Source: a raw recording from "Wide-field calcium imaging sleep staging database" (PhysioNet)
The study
A collection of GCaMP recordings from 12 mice at 16.81 Hz, divided into 10 s epochs that the authors scored as wake, NREM sleep, REM sleep or artefact. It was made for sleep staging from wide-field calcium imaging.

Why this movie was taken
It is one minute of one recording of mouse Ms11, picked by the people who prepared the movie to hold a change of state if there was one, not for what it shows; it may be uneventful. The authors' scores for the six 10 s epochs are awake, awake, awake, NREM sleep, awake, awake. The view is the whole dorsal cortex, front apparently up; single cells are not resolved. Grey level is processed GCaMP signal: mid-grey is baseline, white +1.0%, black -1.0%, one contrast throughout; outside the brain is black. The whole-brain mean appears to have been removed, so shared slow waves are hidden and regions can look opposed. The 504 frames cover 0 to 60 s (about 0.12 s each), each the mean of 2, enlarged 4-fold. No stimulus is mentioned; spatial scale and exact genotype are not given.

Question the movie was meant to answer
How is relative calcium signal distributed over the dorsal cortex through this minute, and does its pattern or timing differ between epochs scored awake and NREM sleep?

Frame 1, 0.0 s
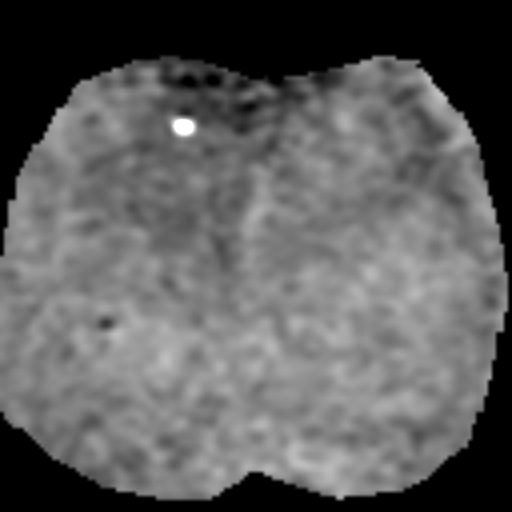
The dorsal cortex of a mouse is being watched through its neurons' calcium. When neurons fire, calcium enters and GCaMP brightens, so each point here sums the activity of many cell bodies and much neuropil; which layers dominate depends on the mouse line [PMC7647397], which is not given. From front to back, the view should span frontal and motor areas, somatosensory cortex, then retrosplenial cortex at the midline with visual cortex beside it. Callosal and thalamic connections commonly make matching areas of the two hemispheres rise and fall together. In other work, arousal keeps wake activity regionally varied, whereas NREM neurons alternate between firing and silence in slow waves that travel across cortex, although such waves also occur in resting wakefulness [PMC5401891]. This minute tests whether such a change shows in the one epoch scored NREM, although removing the brain-wide mean will hide whatever all areas share.

The mouse is now in an epoch scored awake, and no region is strongly engaged relative to the rest. Frontal cortex near the midline sits modestly below baseline, more extensively in one hemisphere, while posterior and lateral cortex lies near or slightly above it. That is a relative tilt, not proof of frontal silence. The tiny saturated frontal spot is too sharp-edged for a population response and is probably a surface or processing artefact.

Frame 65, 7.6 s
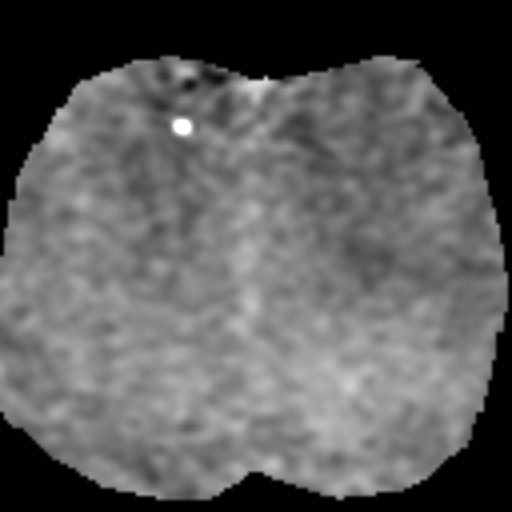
The awake mouse probably makes one brief movement at the very start, after which its cortex shifts regional balance only gently. The posterior border jumps to strong gain at 0.1 s, swings to loss at 0.2 s, deeper in one hemisphere, and is back near baseline by 0.4 s. Calcium could not leave retrosplenial-visual neurons that quickly, so displacement of the brain fits better.

At 1.3 s, patches over parietal and neighbouring somatosensory cortex sit slightly above baseline in both hemispheres, as expected if callosal and thalamic inputs raise matching areas together. The frontal-motor dip largely lifts by 1.7 s, then comes and goes. By 6.3 to 7.6 s, frontal-motor cortex and adjoining somatosensory cortex have slipped about 0.1 to 0.2% below baseline, now also in the hemisphere that was nearer baseline at the start, while posterior cortex stays slightly above. The initial one-sidedness was therefore momentary. Neurons there are probably less active than the brain-wide average; with that mean removed, rising activity elsewhere would look the same.

A narrow midline strip brightens as the posterior border swings at 0.2 s and waxes and wanes through the interval. It could include cingulate and retrosplenial activity, but its thinness along the sagittal sinus and its link to the first movement make blood volume or displacement at least as likely, as does the flickering front edge.

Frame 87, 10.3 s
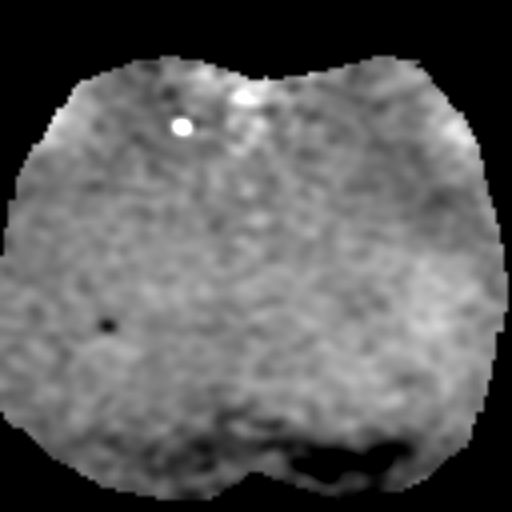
The awake cortex develops one sustained regional bias, then shows an abrupt change that is probably bodily movement rather than neural activity. At 8.1 s, lateral parietal-temporal cortex, perhaps posterior barrel or auditory-association areas, rises modestly above baseline in the hemisphere whose frontal cortex dipped last. It stays raised, with fluctuations, to 10.3 s, while the opposite side shows only a faint match. Local or one-sided sensory input may outweigh callosal coupling here, although a stronger signal from one side of the preparation would also look lopsided. The frontal-motor dip shrinks to a lateral remnant in the same hemisphere.

At 10.0 s the back edge of cortex jumps to saturated gain, and by 10.1 s it has dropped to saturated loss, which starts to shrink by 10.3 s. The anterolateral edges and frontal midline brighten as the loss recedes. Orofacial sensorimotor populations could contribute to the paired anterolateral rise, but a posterior border that reverses within a single 0.12 s step, near large venous sinuses, better fits brain movement, perhaps with some blood-volume change. Such movement would suit the awake score, with no sleep-like wave visible.

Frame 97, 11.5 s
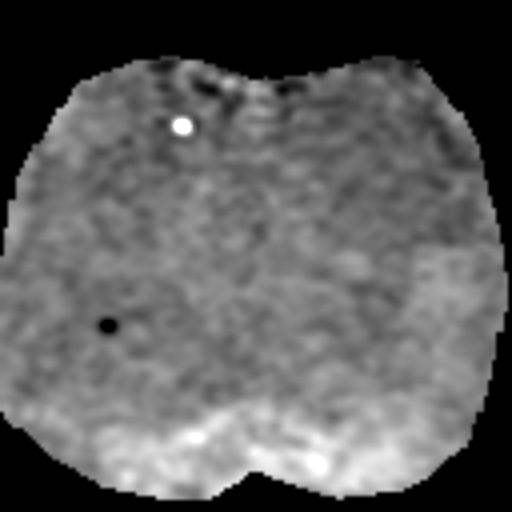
The awake cortex keeps its one-sided lateral bias while the posterior border recovers, pauses for about a second, and then jumps to gain again. The lateral parietal-temporal population strengthens from 10.5 s, peaking near 0.5%, and at 11.1 to 11.2 s the rise spreads weakly into neighbouring posterior cortex of the same hemisphere, with no comparable rise opposite. Lasting about a second inside the cortex, it is probably local neural activity, perhaps driven by lateralised sensory input. It weakens by 11.5 s, partly because removing a mean raised by the posterior brightening lowers everything else.

The posterior loss has largely faded by 10.6 s and stays near baseline until 11.4 s, then gives way within about 0.12 s to a bilateral bright band at 11.5 s. Visual and retrosplenial neurons could fire together there, but the earlier gain and loss along the same border keep brain movement or venous blood volume the likelier source. The midline similarly flips from bright at 10.9 s to dark at 11.1 s, too quickly to suggest sustained firing. The paired anterolateral rise also fades, and no travelling sleep-like wave is evident.

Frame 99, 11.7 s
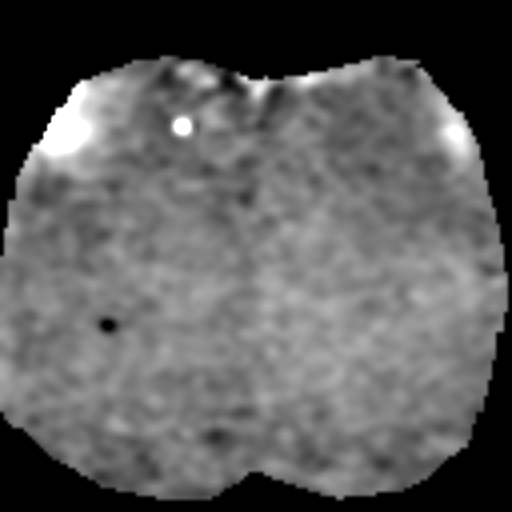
The awake mouse is probably still moving, because the posterior border again changes faster than calcium plausibly could. The bilateral posterior bright band falls to saturated loss by 11.6 s and returns near baseline by 11.7 s. GCaMP usually takes a few hundred milliseconds to decay after firing, and vessel dilation is slower still. Displacement of the brain, perhaps with venous blood pushed mechanically, therefore fits better than the ordinary blood-volume change I allowed earlier. The mild brightening across central cortex at 11.6 s is at least partly what mean removal would produce.

The anterolateral edges follow a different course: one brightens strongly at 11.6 s, then enlarges as its partner joins at 11.7 s, after the posterior loss has ended. Orofacial sensorimotor neurons could be firing with face or jaw movement, though the edge location keeps motion possible. The one-sided lateral parietal-temporal bias no longer stands out, and no sleep-like wave is evident.

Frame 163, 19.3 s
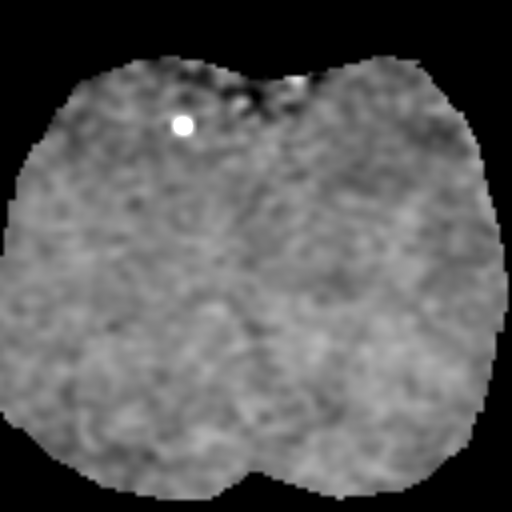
The awake mouse probably moves again, and this time somatosensory and parietal neurons appear to answer it. The strong anterolateral rise has gone by 13.0 s, but one anterolateral edge brightens again at 13.7 s and stays strong to 14.3 s. At 13.8 s the posterior border drops and medial somatosensory-parietal cortex, probably limb or trunk areas, rises by about 0.3% in both hemispheres; by 14.0 s the border has flipped to gain. The border reverses too fast for GCaMP and marks brain motion. The medial rise does not follow it: it stays up for roughly half a second and reaches lateral somatosensory-parietal cortex of one hemisphere about 0.4 s later, while visual areas rise on both sides. That course allows neuronal firing, perhaps from body feedback, spreading through local and thalamic connections.

Frontal-motor cortex meanwhile falls 0.2 to 0.3% below baseline on both sides, deepest at 14.0 to 14.3 s, so the front is briefly low and the back high. Mean removal can exaggerate such a dip but cannot alone create it. The split lasts about a second and has faded by 15.5 s, when the frontal midline and posterior border are bright instead.

From 16.8 to 19.3 s only a faint posterior bias remains, so the mouse has probably become quieter. That alone does not indicate sleep.

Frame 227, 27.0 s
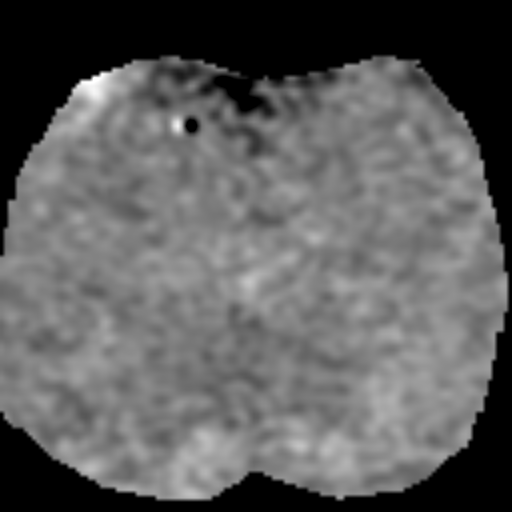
The awake mouse probably moves at least twice, and between these movements its visual-parietal cortex quietens in both hemispheres. At 20.6 s lateral parietal cortex sits slightly low and frontal-motor cortex slightly high. At 21.0 s the posterior border dips on both sides, then brightens strongly on one side by 21.2 s while one anterolateral edge saturates for about 0.3 s. Such fast, uneven changes fit displacement of the brain. The one-sided posterior gain then lasts about two seconds before fading. It is slow enough for sustained retrosplenial-visual firing or blood-volume change, but starting with a jerk it could equally be tissue that stayed displaced. At 24.6 to 24.7 s the border flips from bilateral gain to saturated loss and recovers within a frame, so a second movement is likely.

Visual cortex just in front of the brighter side is low by 21.8 s, and by about 22.8 to 24.0 s both visual-parietal areas lie 0.1 to 0.2% below baseline. A local, paired dip lasting over a second fits reduced firing better than mean removal, though shifted tissue beside the brighter border could add to it.

The frontal spot gains a dark neighbour and is mostly dark by 27.0 s, which supports a gradual sideways shift. The frontal midline loss and one-sided anterolateral gain at 27.0 s probably also include movement. No sleep-like pattern appears.

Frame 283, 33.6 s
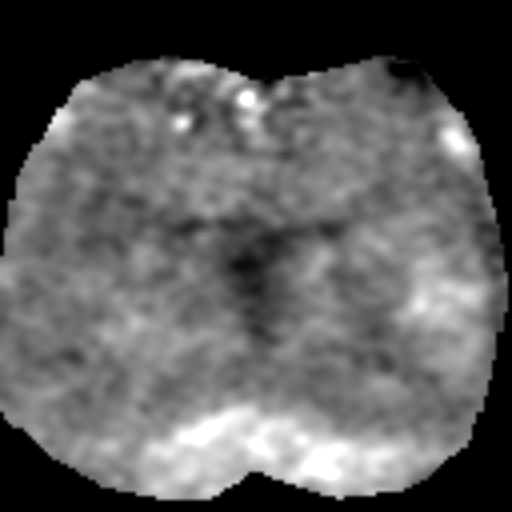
The cortex enters the epoch scored NREM, which begins at 30 s, with a shift that builds over seconds. Just before it, at 29.0 to 29.6 s, parietal-visual areas of both hemispheres dip below baseline, but they recover by 30.3 s. From 31.0 s somatosensory-parietal cortex sits slightly high on both sides. Lateral cortex in one hemisphere, low at 30.3 s, then rises and strengthens to 33.6 s, probably through local firing.

Meanwhile the central midline falls from near baseline at 30 s to about 0.45% below it by 31.7 s and stays low. Cingulate and retrosplenial neurons may have quietened as arousal dropped, but the loss follows a thin line with side arms, much like the sagittal and coronal sutures and their veins. In other head-fixed mice, cortical blood volume rises strongly in NREM [PMC7758068], and blood dims fluorescence [PMC12119086], so a vascular or optical source is at least as likely.

One anterolateral edge brightens from 32.9 s and its partner joins by 33.5 s, before the posterior border jumps to strong gain at 33.6 s. The edges could report orofacial sensorimotor firing, while the sudden posterior gain recalls the probable movement near 11.5 s. A twitch or brief arousal could explain both; retrosplenial-visual firing remains possible. Slow waves shared across cortex would be hidden by mean removal, so their absence here says little about sleep.

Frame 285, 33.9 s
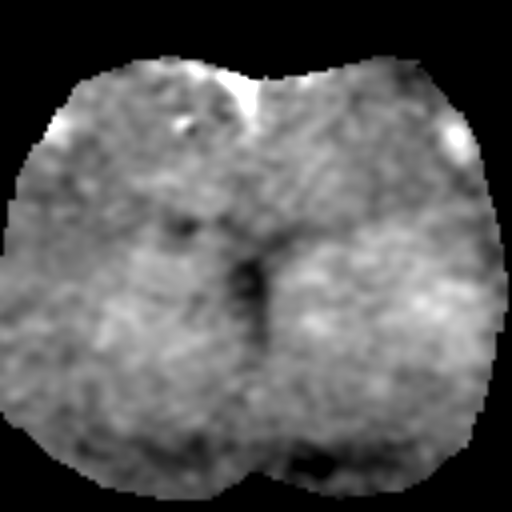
The mouse probably makes a brief movement within the epoch scored NREM. The posterior border swings from saturated gain to saturated loss within about 0.12 s and is still deeply low at 33.9 s. GCaMP could not decay that fast after retrosplenial-visual firing, which makes the firing I left open at 33.6 s unlikely as the main source. Brain displacement fits better, as near 11.5 s, and the frontal midline brightening at the opposite end agrees. A twitch or brief arousal can fall inside a 10 s epoch without changing its score.

Somatosensory-parietal cortex meanwhile looks raised in both hemispheres, but one side's rise is little more than the lift mean removal gives the whole interior while the posterior border is dark. In the other hemisphere, the one with the lateral patch, somatosensory-parietal cortex stands about 0.2% and the patch 0.35% above that lift, so local firing, perhaps with body-sensory feedback, is plausible there. The anterolateral edges stay bright throughout, compatible with orofacial activity or a sustained shift. The central midline loss narrows but persists, so it does not follow the posterior swing.

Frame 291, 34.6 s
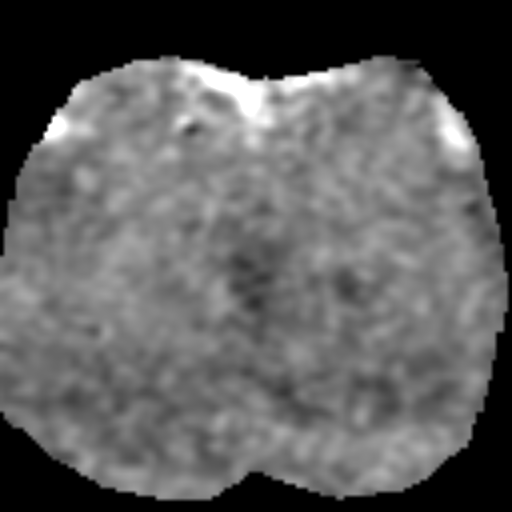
The cortical interior is settling after the probable movement, still within the epoch scored NREM. The broad somatosensory-parietal rise drops sharply by 34.0 s, just as the posterior loss clears, which confirms that mean removal had inflated much of it. The one-sided lateral patch outlasts it, fading unevenly until about 34.5 s and gone by 34.6 s. That pace fits GCaMP decay as local firing subsides. Visual-parietal cortex slips about 0.1 to 0.15% below baseline in both hemispheres from about 34.2 s, so paired posterior areas may be firing less.

The central midline loss weakens by about a third and its side arms blur over about half a second, but it remains clear. Blood volume, optical change or quieter midline neurons could each contribute. The frontal border and both anterolateral edges stay bright, and the frontal gain widens across both hemispheres. A lasting small brain displacement would explain this, although orofacial-motor firing remains possible. Nothing here distinguishes NREM from wake.

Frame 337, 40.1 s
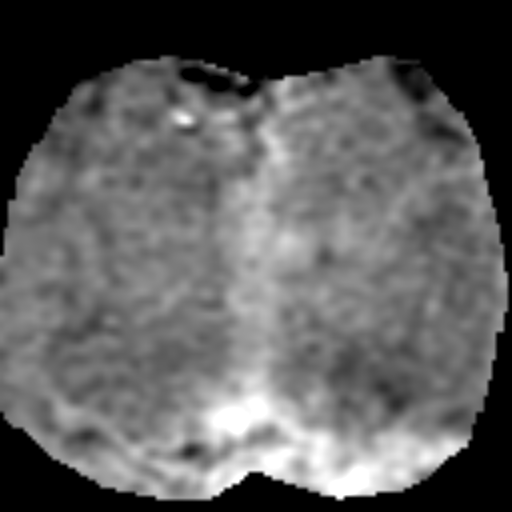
The mouse probably moves or rouses as the epoch scored NREM gives way to one scored awake at 40 s. Until then the cortical interior is quiet, with only weak regional differences: a faint bilateral parietal-somatosensory rise at 36.4 s, and a mild frontal-motor to somatosensory rise in one hemisphere at 37.3 s. The anterolateral gains fade by about 36.4 s, and the frontal gain turns to loss by 37.3 s. The midline loss waxes and wanes but is still clear at 39.1 s, so whatever darkens it lasts through the NREM epoch.

The posterior border breaks the quiet. At 40.0 s one hemisphere's border jumps to gain while the other's falls to saturated loss, and by 40.1 s both are bright, most strongly at the midline and on the side that had just been dark. The midline itself reverses from loss to gain along most of its length over about 0.25 s. Retrosplenial firing on arousal could contribute. However, opposite changes in matching areas, then reversal within one frame, together with fine paired bright and dark lines at the back, favour tilting or sliding of the brain and its vessels. The visual-area dip beside the gain may be real, but movement or mean removal could also produce it.

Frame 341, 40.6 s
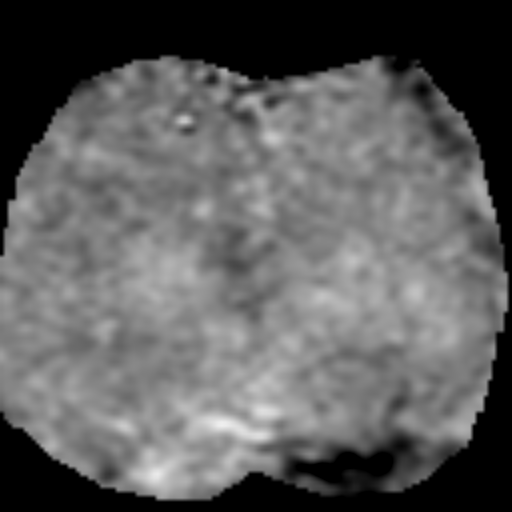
The mouse is probably still moving as it enters the epoch scored awake. The posterior border falls from bright gain to saturated loss by 40.2 s, deepens across both hemispheres at 40.4 s, and by 40.6 s has flipped to mild gain on one side while the other stays dark. Neuronal calcium should not reverse so fast or so unevenly, so tilting or sideways displacement of the brain is likelier. The visual-area dip mostly vanishes within 0.12 s, which makes the local fall in firing I left open at 40.1 s unlikely.

The medial patch just in front of the border, probably retrosplenial cortex, stays raised until 40.4 s and has largely faded by 40.6 s. That pace allows GCaMP decay after firing on arousal, but fine bright-dark pairs beside it suggest shifted vessels. The midline gain flickers, retreats to its frontal half, then gives way to a weak central loss. Parietal-somatosensory cortex is faintly and unsteadily high on both sides, perhaps through mean removal.

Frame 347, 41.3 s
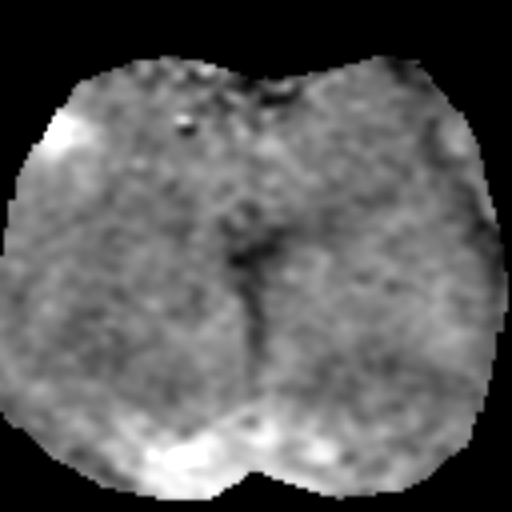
The awake mouse probably keeps moving, with the brain shifting as a whole rather than one cortical region firing. The posterior loss first spreads from one hemisphere across the midline, becoming bilateral by 40.9 s, then recedes at 41.0 s and is replaced by gain on one side at 41.2 s and on both by 41.3 s. Parietal-somatosensory cortex rises at 40.8 s, mainly in the hemisphere with the deeper posterior loss, and subsides as that loss lifts. Mean removal accounts for most of the rise on the weaker side, but the extra 0.15 to 0.2% on the stronger side must come from local firing, tilt or blood volume.

Between 41.0 and 41.2 s the central midline darkens sharply, the frontal border flips from gain to loss and one anterolateral edge saturates, with only a weak partner opposite. Cingulate-retrosplenial calcium should not drop that fast, so this deepening is probably mechanical or vascular; the midline can therefore join these movements, although it did not do so at 33.9 s. Orofacial sensorimotor firing could still contribute to the anterolateral gain, which persists at 41.3 s.

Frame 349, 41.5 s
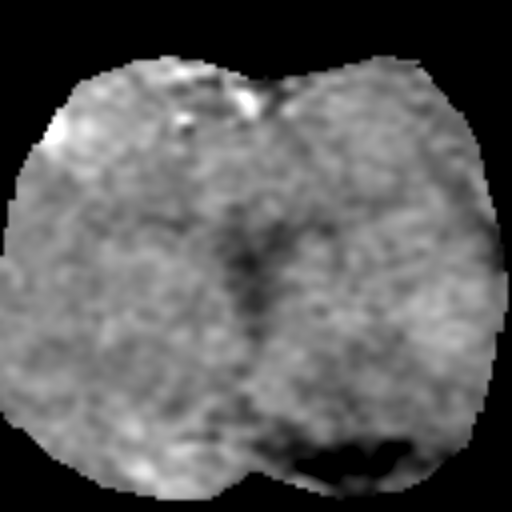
The awake mouse probably keeps moving, and the brain now seems to tilt or slide sideways, because the two hemispheres' posterior borders part company. One side plunges from gain to saturated loss within about 0.12 s and stays there at 41.5 s, while the other only fades to a mild gain. Retrosplenial-visual neurons cannot clear calcium that fast, and the frontal border's simultaneous return to patchy gain also favours displacement. The mild parietal-visual lows beside the earlier posterior gain largely lift as it collapses, so mean removal probably created much of them.

Lateral parietal-temporal cortex of the hemisphere with the posterior loss, already faintly high at 41.3 s, strengthens through 41.5 s. Mean removal would lift both hemispheres equally, so local firing, perhaps from lateralised sensory input, or tilt must add to it. The anterolateral gain shrinks toward its edge, compatible with subsiding orofacial activity or motion. The midline loss weakens and widens from a thin line into a diffuse wedge, so quieter cingulate-retrosplenial neurons could contribute alongside blood volume.

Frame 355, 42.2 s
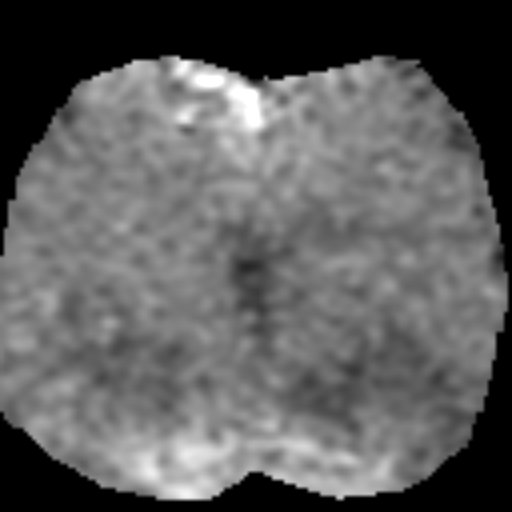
The awake cortex is probably coming out of the fast movement, and slower changes that could be neural now stand out. The one-sided posterior loss shrinks at 41.6 s and clears by 41.7 s, and a gain spans both hemispheres' borders by 42.0 s and then holds. This steadier gain leaves room for retrosplenial-visual firing, though its thin bands suggest displaced vessels.

The lateral parietal-temporal patch outlasts the posterior loss on its side and fades only around 42.1 s. That favours local firing followed by GCaMP decay over tilt or mean removal. The anterolateral gain collapses by 41.7 s and is gone by 41.9 s, as orofacial activity or motion ends.

Visual-parietal cortex meanwhile dips gradually, first in the hemisphere with the posterior loss, then in both by 42.1 to 42.2 s. Mean removal alone cannot make so local a dip, so I gave it too much weight at 41.5 s; these neurons may be quietening. The midline loss weakens, while the frontal gain flickers and ends stronger, so some displacement probably remains.

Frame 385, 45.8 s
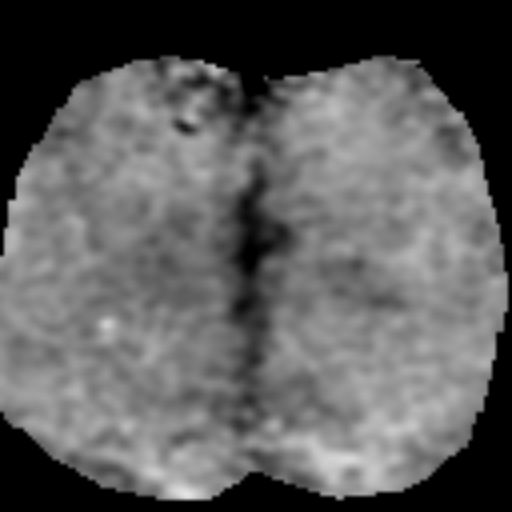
The awake cortex now changes mainly on a slow scale, and its relative quiet shifts from visual-parietal areas to regions further forward. The visual-parietal dip deepens to about 0.25 to 0.35% below baseline near 42.9 s, lasts through 43.4 s in both hemispheres, and largely fades by 44.0 to 44.6 s. Lasting over a second while the frontal border changes independently, it fits reduced local firing. As it fades, from about 43.9 s, a weak low of about 0.1 to 0.15% appears on both sides over what is probably medial trunk-limb somatosensory cortex and lasts to 45.8 s. Paired connections could coordinate this. The two lows overlap briefly as one replaces the other, without a visible sweep between them, so nothing shows a wave travelling forward.

The midline loss waxes and wanes, then runs nearly the full length of cortex at 45.8 s. That thin shape favours sagittal-sinus blood volume or displacement over quiet cingulate-retrosplenial neurons. The frontal border flips from gain to loss, back, and to loss again, while the frontal spot turns dark, so small brain shifts probably continue. The posterior gain settles from about 0.5% to roughly 0.3% on one side and 0.2% on the other, with a brief one-sided drop at 44.4 s. A gain left behind by the fast movement and held for seconds suits tissue resting in a new position, although steady retrosplenial-visual firing is not excluded.

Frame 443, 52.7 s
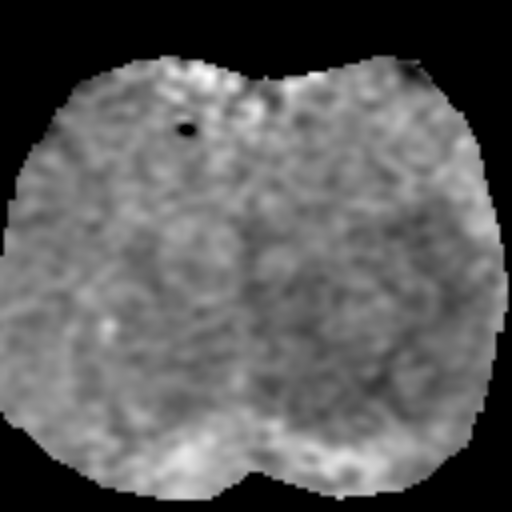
The awake cortex turns lopsided, as one hemisphere goes from a local rise to a broad relative low. Lateral somatosensory cortex there is slightly high near 47.0 s while more medial somatosensory-parietal areas dip on both sides to about 48.7 s. The medial pattern flattens by 49.3 s. At 50.5 s lateral and visual-parietal cortex is high, most clearly on the same side but also in the other hemisphere. From 52.0 to 52.7 s, parietal, visual and lateral somatosensory areas of that first hemisphere lie up to about 0.25% below baseline, with only a mild visual-parietal low opposite. Mean removal cannot create such a difference between hemispheres. Reduced local firing after lateralised input is plausible, but tilt, blood volume or a stronger signal from that side could contribute.

The midline loss thins by 49.3 s, regains side arms at 50.5 s and is nearly gone by 52.7 s. The recurring suture-like shape favours a vascular or optical source. The posterior gain dips briefly near 49.3 s but otherwise holds near 0.2 to 0.4%, even as the frontal border flips from loss to gain by 51.5 s. That steadiness suits a lasting small displacement better than bouts of firing. No sleep-like wave is evident.

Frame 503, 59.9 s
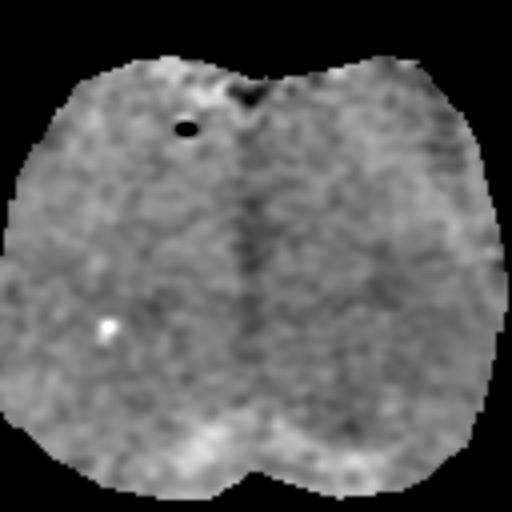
The awake cortex repeats its lopsided quiet, now with a clearer partner in the other hemisphere. The broad low vanishes by 53.9 s, when lateral parietal cortex is slightly high on both sides, and the interior is nearly even at 55.1 s. From about 55.6 to 56.3 s parietal-somatosensory areas dip again, and by 57.5 to 58.7 s the low covers both hemispheres, still broader and deeper on the same side, where lateral cortex stays low to 59.4 s and only partly recovers by 59.9 s. Reduced firing coordinated by callosal or thalamic inputs is plausible. Its return makes a recurring fluctuation likelier than the single aftermath of lateralised input I proposed at 52.7 s. Lateral cortex of that hemisphere has fluctuated about three times as strongly as its partner over the whole minute, so unequal signal strength probably adds to the asymmetry.

The midline loss is sharp at 53.9 s, faint at 55.1 s and back later, while the frontal notch darkens and recovers, again suggesting vessels or small brain shifts.

The minute ends without a pattern that clearly separates wake from NREM. Slow residual fluctuation in the NREM epoch was no stronger than in wake, bilateral lows and probable movements occur in both, and mean removal hides any shared slow waves.

